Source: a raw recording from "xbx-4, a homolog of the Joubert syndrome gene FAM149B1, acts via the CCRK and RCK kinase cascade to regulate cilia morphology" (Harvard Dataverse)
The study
The authors study XBX-4, the worm homolog of the Joubert syndrome protein FAM149B1, in sensory cilia. They film GFP-tagged XBX-4 in amphid, phasmid and AWA cilia of wild type and dyf-18 mutants (DYF-18 is the worm CCRK kinase), and make kymographs and particle velocity measurements.

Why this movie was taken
It is one of several dyf-18 mutant recordings of the tail, at the cilia of the phasmid sensory neurons. All recordings were deposited, including those filed as not moving or discarded, so particle movement cannot be assumed. Grey is XBX-4::GFP, expressed from the xbx-4 promoter (promoter and tag order inferred from the file name); dendrites and tissue autofluorescence may also show. Single plane, one channel (488 nm), 512 x 512 px, 0.133 µm per pixel, 296 frames 0.301 s apart, 0 to 88.7 s. No stimulus is recorded; age, immobilisation and body orientation are unknown. Frames are lightly smoothed, with fixed contrast (gamma 0.56; bright spots may clip) and no bleach correction. The stack was probably motion-aligned: shifting black borders and whole-image jumps or rotations can be artefacts.

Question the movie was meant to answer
Where is XBX-4::GFP in phasmid cilia of a dyf-18 mutant, and do any GFP particles move along them, in which direction and how fast?

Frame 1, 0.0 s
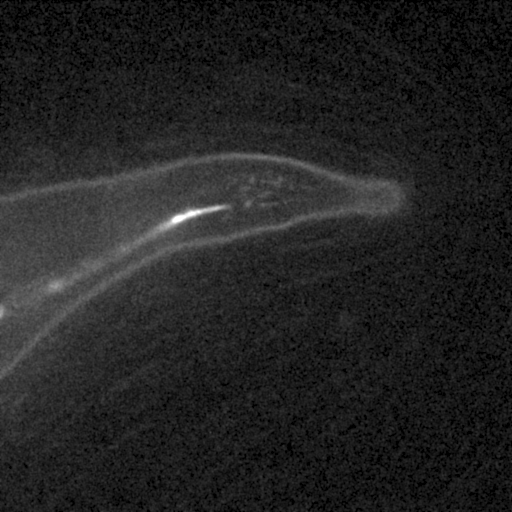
Phasmid neurons PHA and PHB send dendrites back through each side of the worm's tail, and each dendrite ends in a sensory cilium that samples chemicals through a pore in the cuticle. In wild-type worms, kinesin-II and OSM-3 carry IFT trains from the ciliary base to the tip, and dynein-2 returns them. DYF-18, the worm CCRK kinase, acts with the MAK-family kinase DYF-5 to help control ciliary length and motor use in other studies. Vertebrate FAM149B1 is linked to this kinase pathway, so the experiment asks whether XBX-4 still enters the cilium and travels along it without DYF-18.

XBX-4::GFP is already strongly concentrated at the ciliary end of the dendrite. The signal peaks at what is probably the ciliary base and narrows toward the tail tip, forming a streak about 8 µm long. Loss of DYF-18 therefore does not abolish ciliary entry here, although PHA and PHB may overlap within this streak. The fainter strand toward the body is probably dendrite, and its swellings may be GFP accumulations or parts of other cells. The cuticle outline and the specks beyond the cilium look like autofluorescence. One frame cannot show whether XBX-4 is moving, docked or diffusing.

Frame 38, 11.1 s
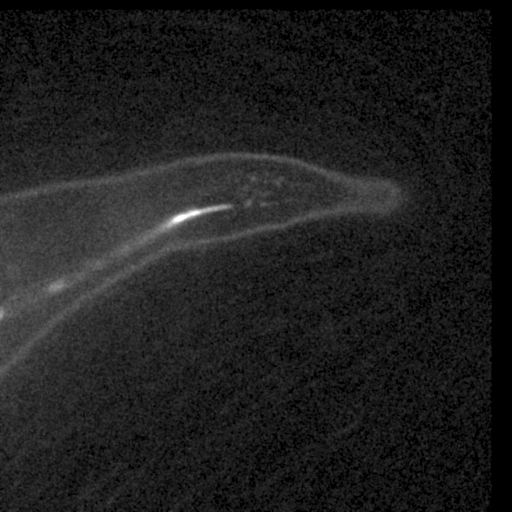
XBX-4::GFP holds a steady overall distribution in the phasmid cilium over these 11 s while some of it moves outward along the distal shaft. One faint packet advances toward the tip over the first 5 s, from about 5 to 6.5 µm beyond the basal peak, at roughly 0.3 µm/s, and it fades out where the shaft ends. Fainter brightness fluctuations along the rest of the shaft drift the same way at a similar speed. This looks like anterograde transport, probably on IFT trains, although no motor is labelled. It is slower than the 0.5 to 1.3 µm/s usual for trains in wild-type worms.

The streak keeps its length and taper, so this traffic neither empties the basal pool nor builds up XBX-4 at the tip. The two bright patches near the probable base stay in place about 2 µm apart, although the brightest signal is clipped and could hide movement there. No packet is seen returning. The swelling on the probable dendrite stays about 18 µm from the base, so it is not a transport packet.

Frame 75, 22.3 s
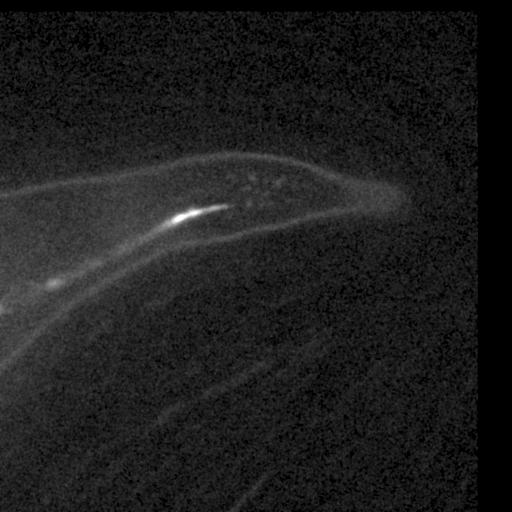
XBX-4::GFP keeps moving from the proximal cilium toward the tip during these 11 s, as faint packets riding on a stable pool. One advances about 1 µm at 12 to 15 s, another about 1 µm nearer the tip at 18 to 21 s, and a brighter one leaves the distal side of the proximal pool at about 17 s and is some 2.5 µm from the basal peak by 22.3 s. They travel at roughly 0.2 to 0.4 µm/s, all outward, so without DYF-18 the cilium still carries XBX-4 along its axoneme, but slowly.

The pool remains strongest at the probable base, as two fixed bright patches about 2 µm apart. They could be local pools in one cilium or the offset bases of PHA and PHB. The shaft ahead of the brightest packet dims by about a quarter, as if little XBX-4 had been delivered there recently, but the cuticle dims too, so refocusing probably contributes. The distal end moves no more than its frame-to-frame scatter. The dendritic swelling stays about 18 µm from the base, which fits a stationary accumulation or part of another cell.

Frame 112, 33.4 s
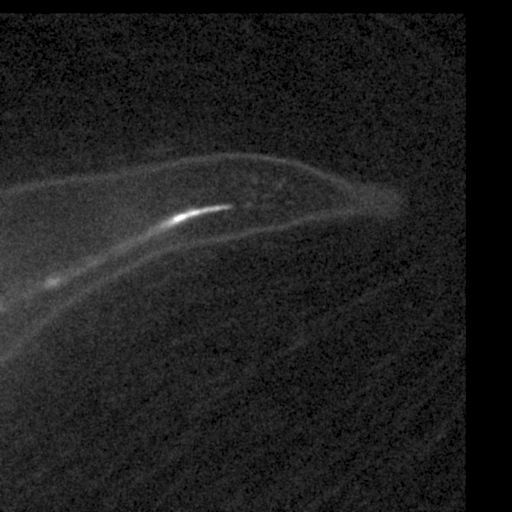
XBX-4::GFP packets advance along the distal shaft of the phasmid cilium most clearly in this interval. The bright packet that left the proximal pool carries on to nearly 4 µm beyond the basal peak at about 28 s, at 0.25 µm/s. A second one follows from about 30 s, roughly 3 µm beyond the peak. Both move relative to the basal patches, which stay fixed, so shifting of the tail cannot explain them. The speed is about a third of the roughly 0.8 µm/s that the same reporter shows in one wild-type phasmid recording, which fits slow or poorly coordinated kinesin-2 motors. Loss of DYF-5, the kinase that DYF-18 activates, is reported to slow them (work cited in PMC9391949).

The distal shaft recovers most of the brightness it had lost at 22.3 s. Bleaching cannot restore signal, so newly delivered XBX-4, refocusing or both must be responsible. The distal end reads up to about 0.5 µm nearer the tail tip, but that faint end varies almost as much between neighbouring frames, so it is not evidence of growth. No packet is seen returning. The specks beyond the cilium keep their arrangement and are probably tissue granules.

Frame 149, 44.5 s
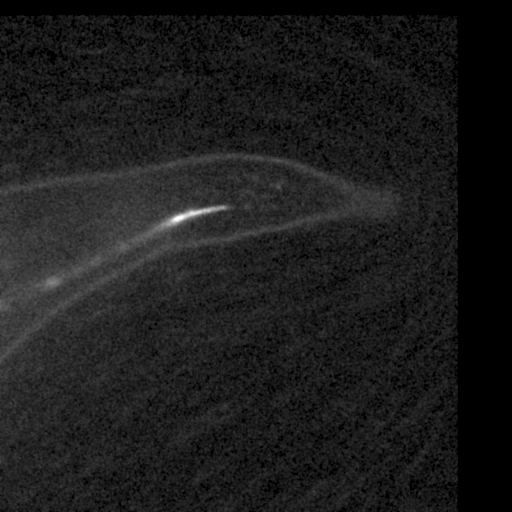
XBX-4 continues to move outward through the phasmid cilium while the base-weighted pool stays in place. The packet that set out at about 30 s reaches nearly 5 µm beyond the basal peak by 37 s, and another crosses the last part of the shaft between 40 and 45 s. Both go at only about 0.2 to 0.25 µm/s. Traffic in the thin distal part shows that XBX-4 is carried past the proximal pool, where in wild type OSM-3 works alone and faster than the paired motors (PMC3555962). Slow movement there suggests impaired OSM-3, or kinesin-II still on the train, but neither motor is visible here.

The tip does not brighten lastingly as packets arrive, so XBX-4 probably leaves it by routes too faint or too diffuse to follow. No returning packet can be seen. The two basal patches remain about 2 µm apart and vary in contrast, probably with focus. The distal end appears about 0.5 µm nearer the base than at 33.4 s, but the cilium and the granules beyond it hold their positions to about 0.1 µm, so this is the faint end fading in and out of detection and not ciliary shortening.

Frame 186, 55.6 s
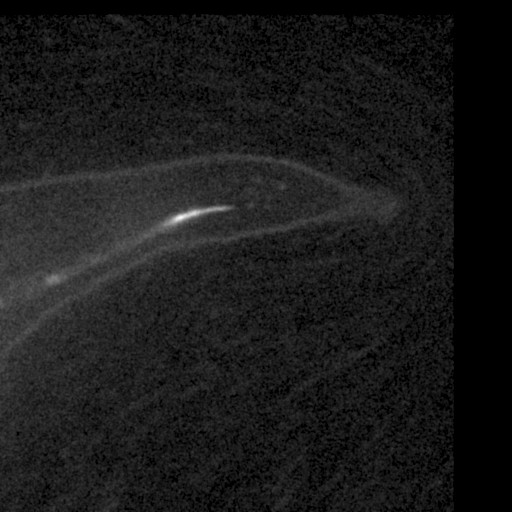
XBX-4 keeps its base-weighted distribution in the phasmid cilium, and outward movement is still present but weaker. The clearest packet creeps less than 1 µm toward the tip between 49 and 53 s at about 0.2 µm/s, and the fluctuations along the shaft as a whole still drift outward at about 0.3 µm/s, with no inward counterpart. At about 48 s a stretch of shaft over 1 µm long brightens all at once. That is too sudden and too widespread for the slow packets and is more likely focus.

Nothing indicates ciliary growth or shortening. The cilium and the granules beyond it keep their positions to about 0.1 µm, so the small changes in the apparent distal end lie within the scatter of that faint signal. The swelling and the dendrite drift slightly sideways relative to the cilium, so the tail is turning a little while the cilium is held steady by alignment. The proximal peak is now dimmer, in step with dendrite and cuticle, as expected of bleaching and not of XBX-4 leaving the cilium.

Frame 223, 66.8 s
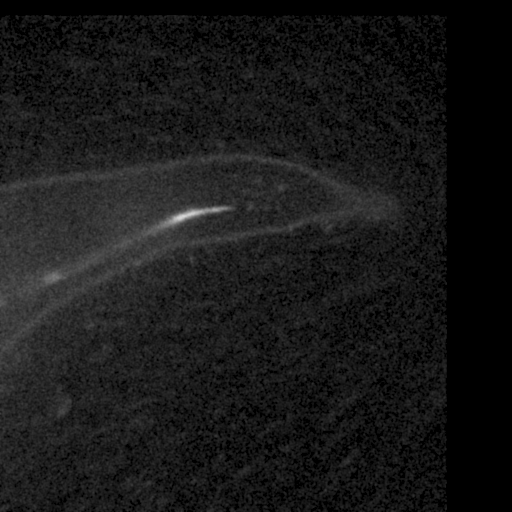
XBX-4 travels outward again in a distinct packet, the fastest clear one so far. It starts about 2.5 µm beyond the basal peak at 59 s and reaches nearly 5 µm by 66 s, at close to 0.4 µm/s. It brightens the shaft visibly as it passes, while the two basal patches stay where they were. The basal signal is no longer clipped, and here too no packet can be followed within the pool itself, probably because the standing signal is so strong.

The cilium and the granules beyond it stay in place to about 0.1 µm, and the distal end changes no more than its usual scatter, so there is no net change in ciliary length. All the movement detected is toward the tip. A returning packet as slow and about as bright as these should have been noticeable, but a fainter or faster one could be missed, so retrograde transport is unresolved rather than absent. The dendritic swelling keeps its distance from the base but drifts slightly sideways with the dendrite. Faint elongated objects come and go outside the body and are probably bacteria or debris in the mount rather than ciliary particles.

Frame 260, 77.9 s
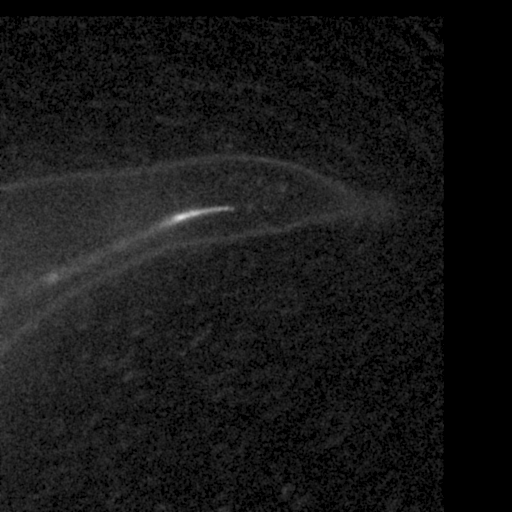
XBX-4 remains in the phasmid cilium as the same base-weighted pool, with no net entry, exit or change in ciliary length. Faint brightening still seems to drift toward the tip at about 0.3 µm/s, but the signal has dimmed so far that this is barely distinguishable from chance and no single packet can be followed reliably. The weaker traffic may therefore reflect poorer detection rather than a real fall in transport.

The proximal pool, the distal shaft, the dendritic swelling and the cuticle all dim by about a tenth over these 11 s. Their shared fading points to bleaching, perhaps with slight refocusing as the tail tip blurs, rather than XBX-4 leaving any one of them. The basal patches and the distal end keep their positions. The distal signal has now persisted for nearly 78 s although packets have been crossing the shaft, so arriving XBX-4 must be balanced by loss or by return that is too faint to see, alongside a pool that may be anchored.

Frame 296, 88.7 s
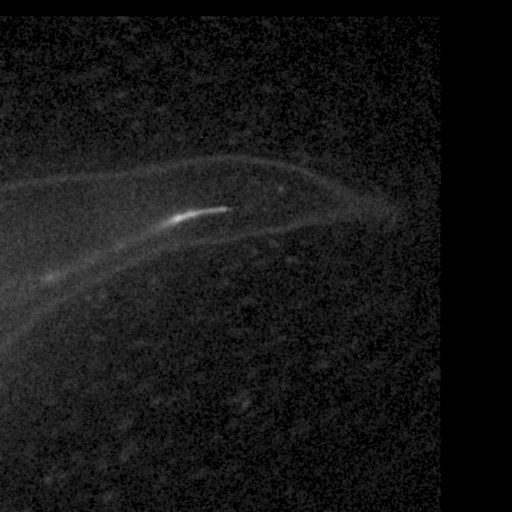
XBX-4 ends the recording as a base-weighted pool in the phasmid cilium, with no sign of growth, shortening or selective loss. The cilium and the granules beyond it stay in place to about 0.1 µm. The two basal patches are still about 2 µm apart. The pool, the distal shaft, the dendrite and the cuticle have each fallen to about half their starting brightness, which is what bleaching of a stable pool would produce. The distal shaft has not gained on the base and looks slightly weaker relative to it than at 77.9 s.

No outward or inward movement can be separated from noise in these last 11 s, probably because the signal is so dim. Over the recording, though, loss of DYF-18 leaves XBX-4 able to enter the cilium, persist there for nearly 89 s and move along it. The packets followed earlier all went toward the tip, at about 0.2 to 0.4 µm/s. Retrograde movement was never resolved, and one animal cannot show how typical this slow traffic is of the mutant.

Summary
The phasmid neurons PHA and PHB end in sensory cilia near the tail tip. In wild-type worms, kinesin-II and OSM-3 supply such cilia by carrying IFT trains outward, and dynein-2 returns them. DYF-18/CCRK activates DYF-5 and limits ciliary length (PMC9391949). In this dyf-18 animal, XBX-4 is already in the cilium at 0 s, peaking near the probable base as two fixed patches about 2 µm apart and thinning over about 8 µm toward the tail tip. That arrangement lasts to 88.7 s with no growth, shortening or lasting tip build-up. On top of this standing pool, faint XBX-4 packets move slowly toward the tip, most clearly at 0 to 5, 17 to 28, 30 to 37 and 59 to 66 s. Pool, shaft, dendrite and cuticle fade together to about half, which fits bleaching rather than XBX-4 leaving. The dendritic swelling stays about 18 µm from the base and drifts about 1 µm sideways with the dendrite as the tail turns.

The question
The movie answers this in large part. XBX-4 is in the phasmid cilium throughout, strongest near the probable base and continuing along a thin distal shaft, with weaker signal in the probable dendrite. Some of it moves. Packets on the distal shaft travel from base to tip at about 0.2 to 0.4 µm/s, and the shaft signal as a whole drifts outward at about 0.3 µm/s until nearly 67 s. No such drift appears in the dendrite, and the basal patches stay fixed, so tail motion does not explain it. No packet was followed inward. Slow returning packets of similar brightness should have been seen, but faint or fast ones could be missed, and movement inside the bright basal pool is hidden, with clipping adding to this until about 50 s. One wild-type recording of the same reporter gives about 0.8 µm/s outward, so transport here looks roughly three times slower. That compares one animal with another. In a second dyf-18 recording I could not detect clear movement.

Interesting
1. XBX-4 moves along the distal shaft, but slowly. Loss of DYF-5 is reported to slow kinesin-2 motors (work cited in PMC9391949), so weak DYF-5 activation could slow XBX-4's carriers. Confidence is high for outward movement, moderate for the slowing and low for the cause. Filming XBX-4 with OSM-3, kinesin-II and an IFT protein in wild type, dyf-18 and dyf-5 would test it.

2. Packets arrive, yet the tip does not fill and none is seen returning. XBX-4 may drop off and diffuse back, or return in faint or fast trains. Confidence is low. Photobleaching the distal half and watching recovery, with a dynein-2 marker, would separate these.

3. XBX-4 is broad and strong over roughly the first 3 to 4 µm, in two patches, then thin distally. This could match middle and distal segments, or PHA and PHB cilia that overlap with offset bases and ends. Confidence is low to moderate. A transition-zone marker and single-neuron promoters would tell. The stationary dendritic swelling, perhaps stalled XBX-4 or part of another cell, needs a PHA/PHB membrane marker.

